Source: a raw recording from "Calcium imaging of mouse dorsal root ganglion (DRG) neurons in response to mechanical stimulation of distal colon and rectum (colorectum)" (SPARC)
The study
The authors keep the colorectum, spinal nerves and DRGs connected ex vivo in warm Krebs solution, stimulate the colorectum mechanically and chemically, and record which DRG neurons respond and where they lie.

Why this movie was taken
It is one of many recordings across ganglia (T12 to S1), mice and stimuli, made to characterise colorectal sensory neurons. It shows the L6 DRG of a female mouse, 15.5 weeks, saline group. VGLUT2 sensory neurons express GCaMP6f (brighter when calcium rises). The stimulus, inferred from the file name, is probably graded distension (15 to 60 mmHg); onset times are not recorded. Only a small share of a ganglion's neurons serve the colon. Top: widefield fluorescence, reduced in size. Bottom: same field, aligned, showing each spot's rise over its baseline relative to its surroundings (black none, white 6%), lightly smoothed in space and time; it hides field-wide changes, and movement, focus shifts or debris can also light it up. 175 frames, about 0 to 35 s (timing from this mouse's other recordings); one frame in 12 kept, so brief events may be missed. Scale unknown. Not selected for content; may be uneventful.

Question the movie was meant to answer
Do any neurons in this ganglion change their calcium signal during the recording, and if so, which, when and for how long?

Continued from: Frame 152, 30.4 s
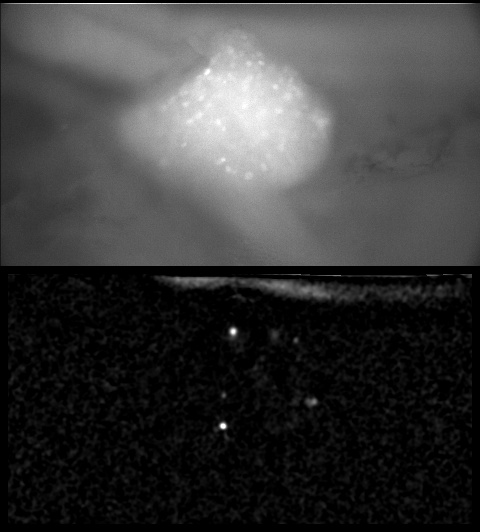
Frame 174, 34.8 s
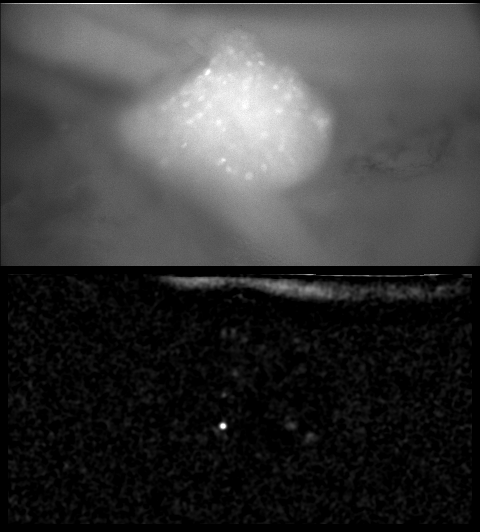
The gut is probably unloaded for the rest of the recording, and the stretch-linked neurons fall silent, the tip neuron last. Its signal decays smoothly from 7.6% to about 1.5% by 32.6 s, fitting calcium clearance with a few late spikes. It then jumps by nearly 3% within 0.2 s at 32.8 s, peaks near 5% at 33.2 s and decays again to under 2% by 34.8 s. The ganglion hardly moves, so this is probably one or two spikes without a stretch step, either afterdischarge or spontaneous firing. A weaker patch beside it lends the final residue its two-lobed look.

The outer paired site on the flank facing the dark strands clears to under 1% by about 32.5 s and does not return, as expected of an afferent that fires only under stretch. Two diffuse patches emerge in the rounded lower flank from about 31 s and persist; their slow, weak rise could be a change of focus.

The lower-margin signal stays near 10%, about 14 s after it appeared and nearly 5 s after the last release. Its constancy would require unbroken firing or a saturated, overloaded cell. A settled particle or lasting optical change explains it at least as well, and nothing ties it to the colorectum.

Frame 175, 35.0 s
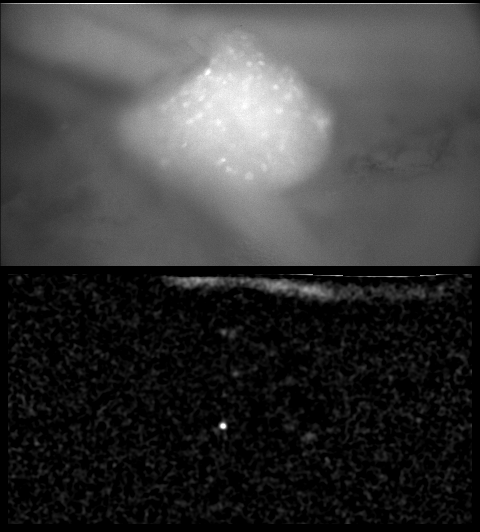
The lower-margin signal is unchanged in the last frame, about 14.5 s after it appeared. If it is a neuron, its calcium is held at one level to the end, with no decline to mark when firing stops, so the movie gives only a minimum duration. If it is a settled particle, this constancy is simply what it would show.

The rest of the ganglion gives no new event. The tip neuron stays at the low level it reached by 34.8 s, so it has not fired again detectably. In the rounded lower flank, the more central diffuse patch and its neighbour look weaker, and the faint spot between the lower-margin site and the centre nearly disappears. The ganglion does not shift in these 0.2 s and the dark strands outside it are as sharp as before, so movement does not explain this. The final image has less neighbouring time to be smoothed with, and its background is half again as noisy, so such small losses cannot be read as calcium clearance.

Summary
L6 sensory neurons carry signals from the gut to the spinal cord; spikes that invade a soma admit calcium, which GCaMP6f reports until it is cleared. The ganglion lay still for 5 s, was then displaced and held four times (about 5.2-10.3, 11.7-16.8, 18.3-23.2 and 24.7-29.9 s), mostly farther each time, and slid partly back between. This fits the four 5 s pressure steps (15, 30, 45, 60 mmHg) of earlier work in this preparation (PMC6513768), so the movement probably marks the stimulus. The same pattern occurs in two other distension recordings of this ganglion, but not in a mucosal flow recording. A neuron near the tip was silent in the first hold, reached 8% or more in the second, and returned irregularly in the third and fourth. An outer soma on the flank facing the dark strands ramped up in holds two to four, to about 4, 5 and 7%, and cleared after each. A spot at the lower margin rose over about 4 s from 20 s and then stayed constant, ignoring the later stretch and both later releases. Most VGLUT2 somata did not change.

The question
Yes: at least two neurons probably changed their calcium signal in step with distension. The tip neuron rose at 12.1-12.5, 18.5 and 25.1 s, began falling about 0.4 s after the second release, and fired again at 32.8 s without a stretch step. The outer flank soma was raised at about 12.5-17.3, 18.5-23.9 and 24.7-31.4 s. Both repeat this order in the two other distension recordings and show no such responses under mucosal flow, as expected of high-threshold colorectal afferents. A neighbour of the outer soma (clear mainly in hold four) and an upper-flank site nearer the tip are likely but weaker. The inner paired site rose about equally in every hold and tracked displacement, so it is either a low-threshold afferent or an artefact. The lower-flank soma (6-15 s), the central soma (about 13.5-28.5 s) and the original candidate (from 1.4 s, before any movement) did not follow the steps. The lower-margin spot is strong, but does not look stretch-driven. The steps are inferred from movement, since no pressure was recorded.

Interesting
1. The tip and outer somata skip the first hold although the ganglion moves then too, and the outer one grows with each later hold. They could be high-threshold afferents coding noxious pressure. Confidence in the locking is good, in the class moderate, because displacement also grows. Recorded pressure, randomised step order and stretch of the nerve without gut filling would test this.

2. The lower-margin spot is narrower than other responding somata, lies beside the centre of the soma beneath, holds 10% with almost no fluctuation, and is absent from three other recordings of this ganglion. It could be a settled bright particle, or a small overloaded or damaged neuron. I lean toward not calling it a response. Optical sections, and blocking spikes with lidocaine, would decide.

3. The tip neuron peaks early and sags in the third hold while the outer soma keeps climbing. They may be more rapidly and more slowly adapting afferents. Confidence that the time courses differ is good, but the cause is uncertain. Longer steps at the full frame rate, with single-fibre recording, would show the spike trains.

